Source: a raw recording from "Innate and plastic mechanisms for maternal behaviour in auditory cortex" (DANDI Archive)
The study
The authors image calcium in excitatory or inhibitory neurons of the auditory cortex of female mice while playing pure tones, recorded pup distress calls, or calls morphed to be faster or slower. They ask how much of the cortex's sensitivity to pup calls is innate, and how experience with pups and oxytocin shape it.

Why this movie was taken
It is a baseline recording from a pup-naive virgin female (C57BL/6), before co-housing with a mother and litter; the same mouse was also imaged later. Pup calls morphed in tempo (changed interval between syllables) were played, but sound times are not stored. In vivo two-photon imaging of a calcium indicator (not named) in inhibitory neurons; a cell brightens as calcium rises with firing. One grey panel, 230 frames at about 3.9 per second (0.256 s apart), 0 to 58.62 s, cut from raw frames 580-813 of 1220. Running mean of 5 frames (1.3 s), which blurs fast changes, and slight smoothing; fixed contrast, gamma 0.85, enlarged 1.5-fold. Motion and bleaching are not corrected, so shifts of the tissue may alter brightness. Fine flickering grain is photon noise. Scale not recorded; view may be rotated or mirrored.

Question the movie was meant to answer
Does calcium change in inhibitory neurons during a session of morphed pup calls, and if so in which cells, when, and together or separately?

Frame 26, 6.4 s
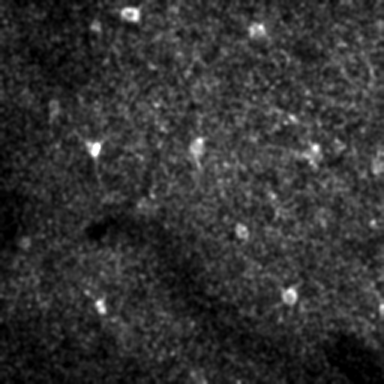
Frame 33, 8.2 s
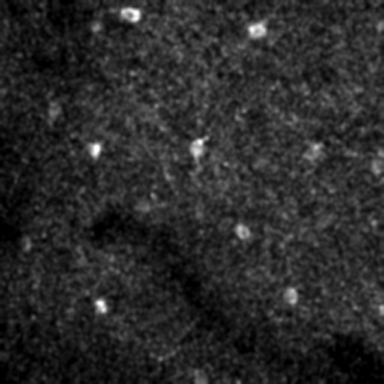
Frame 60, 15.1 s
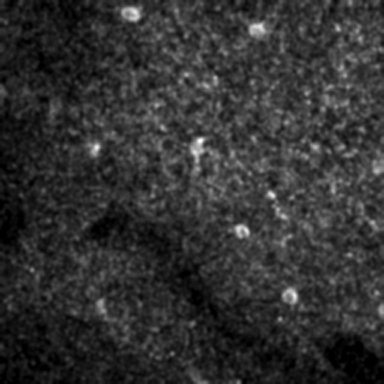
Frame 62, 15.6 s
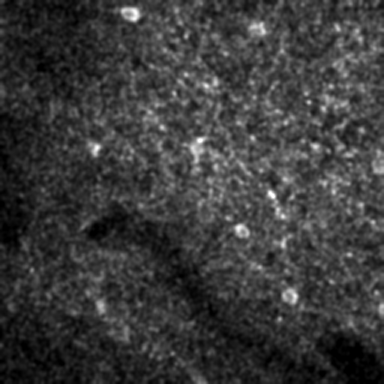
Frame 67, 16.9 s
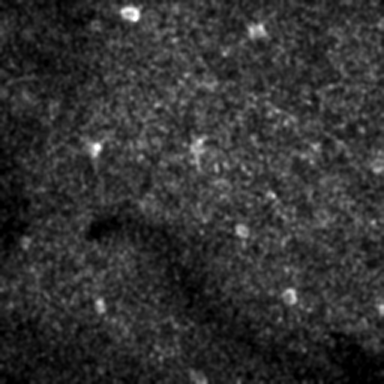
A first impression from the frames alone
The shared rises seem to come in two recurring patterns: rises 1, 5 and 6 against rises 2, 3 and 4. In the close-ups at 6.4-6.7, 46.1-46.8 and 56.3-57.3 s the same set returns: the across-neurite soma is full, a compact spot on the farther neurite is bright, and a short tilted process beyond the soma is visible. The central and compact cells are also bright in these rises. At 15.6-16.9 and 26.4-28.4 s this set is weak or absent although the neuropil is at its strongest. At 38.4 s the soma is visible but the spot and process are faint. So recruitment may be a repeatable choice between patterns, not a random subset each time. Different call tempos recruiting different cells could do this. A slightly different imaging depth in the two groups of rises could also do it. The faint ring past the compact cell appears in rises 3 and 6 and so does not respect this split.

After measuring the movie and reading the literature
One cell changing, not two population patterns
Spots that seemed to join only three of six shared brightenings largely belong to one nerve cell whose brightness changes with its firing, and probably also with focus, so two recurring group patterns are not shown.

Two claims are made: that certain structures brighten in rises 1, 5 and 6 but not 2, 3 and 4, and that this shows two recurring recruitment patterns. The first is partly right. The second is not supported, and its decisive tests (call identity, depth stack, more rises) cannot be run here.

Six field-wide rises occur about ten seconds apart. They fit a 40-frame grid shared with 2 of 2 movies of other animals, but not the session of the same field, so sound-locking is likely, not shown. Soma and spot are brighter in rises 1, 5 and 6. The process is less clear: rise 2 nearly equals rise 1. L101 follows the split; the compact cell and faint ring do not. The split is best of ten, but six events cannot give p below 0.1, and neuropil does not form two groups.

In a second movie of the same field the process branches from the soma, so at least two of the three named structures are one neuron. Soma and spot co-vary in 2 of 2 movies (r 0.56), so the spot may be another branch; that is inferred. Soma and process not being independent removes much of the appearance of an ensemble.

That soma and process vanish together in frames 122-131 of the second movie as the picture jumps sideways while other cells stay. This looks like leaving the focal plane. The accompanying change in cell-free pixels, applied to the main movie, tracks the soma in quiet frames (r -0.59) and separates rises 1, 5, 6 from 2, 3, 4, though not in the top or bottom parts alone. Its strength is unremarkable: 211 of 993 arbitrary templates separate as strongly. However, templates from moments when the soma changed agreed in sign in 134 of 138 cases, against 215 of 414 when it did not. The soma's brightness is therefore tied to a field-wide image state, most simply depth.

Depth is not the whole answer. With that state and the global signal removed, the spot still separates the groups and soma, spot and L101 still co-vary; before rise 4 the state favoured visibility, yet the spot stayed dim. Trial-varying firing of this neuron is the main rival, at about 35% against 50% for focus.

Differing ensembles for one sound, discrete local states and depth-driven false correlations are all in print. Running averages cannot produce differences between rises; imaging one uncorrected plane can. Nothing new is established.

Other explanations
1. Trial-variable firing of this neuron, with others independent (about 35% as main cause). For: soma and spot step up at rise onset; residual differences after removing the state template; residual soma-L101 r 0.40, p 0.005. Against: field-wide structural change accompanies the soma.
2. Two repeatable inhibitory ensembles, chosen by tempo or otherwise (about 7%). For: L101 follows; best of 10 splits. Against: compact cell and ring break it, rise 4 is intermediate, neuropil gives no two groups, minimum p 0.1. Untested: call identity.
3. Chance subset named afterwards (about 8% as the whole story).
4. Saturation, bleaching, splice: saturated pixels 0.03%, stable baseline, in-plane shift below 1 px; unlikely.

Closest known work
Nearest: PMC4697675 (abstract opened): local populations in mouse auditory cortex fall into a small number of activity states for sounds; it cites Bathellier et al. 2012 (not opened). Same: a few recurring patterns. Differs: many sounds and a model; here such states are not established, so nothing new is left.
PMC12685297 (passages opened): repeats of one sound activate differing ensembles. Differs: presumed excitatory, co-tuned ensembles, holography.
PMC7318612 (passages opened): axial motion alters brightness and apparent correlations of small structures, including VIP interneuron synapses. Differs: visual cortex, reference volume available.
PMC8387235 (passages opened): related co-housing work with photometry and tetrodes; no cell-level inhibitory patterns in the passages read.

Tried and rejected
Centre/rim ratio of ring-shaped cells as focus measure: no relation to the soma (r 0.11, 0.04, 0.01). First process ROI was misplaced (negative values) and redrawn. Similarity to the rec_15980880 mean rose in every rise whatever the group, so it tracked activity. First principal component of cell-free pixels tracked the soma in quiet frames but did not separate the rises. Soma-process partial correlation in the main movie is not significant (r 0.21, p 0.14), nor is spot-process in rec_15980880 (r 0.22, p 0.08). An earlier draft said the right part failed to separate; a check shows it does.
Side finding: rises follow raw frames divisible by 40 in the main movie and in 2 of 2 movies of other animals (rank 1-3 of 40 phases). Rec_15980906 fits loosely (rank 7) and rec_15980880 not at all (rank 25). Pooled p 0.016.
Processing: the 5-frame mean blurs timing but cannot create differences between rises 10 s apart; the single optical plane without depth correction can; the 230-frame excerpt limits the test to six events.

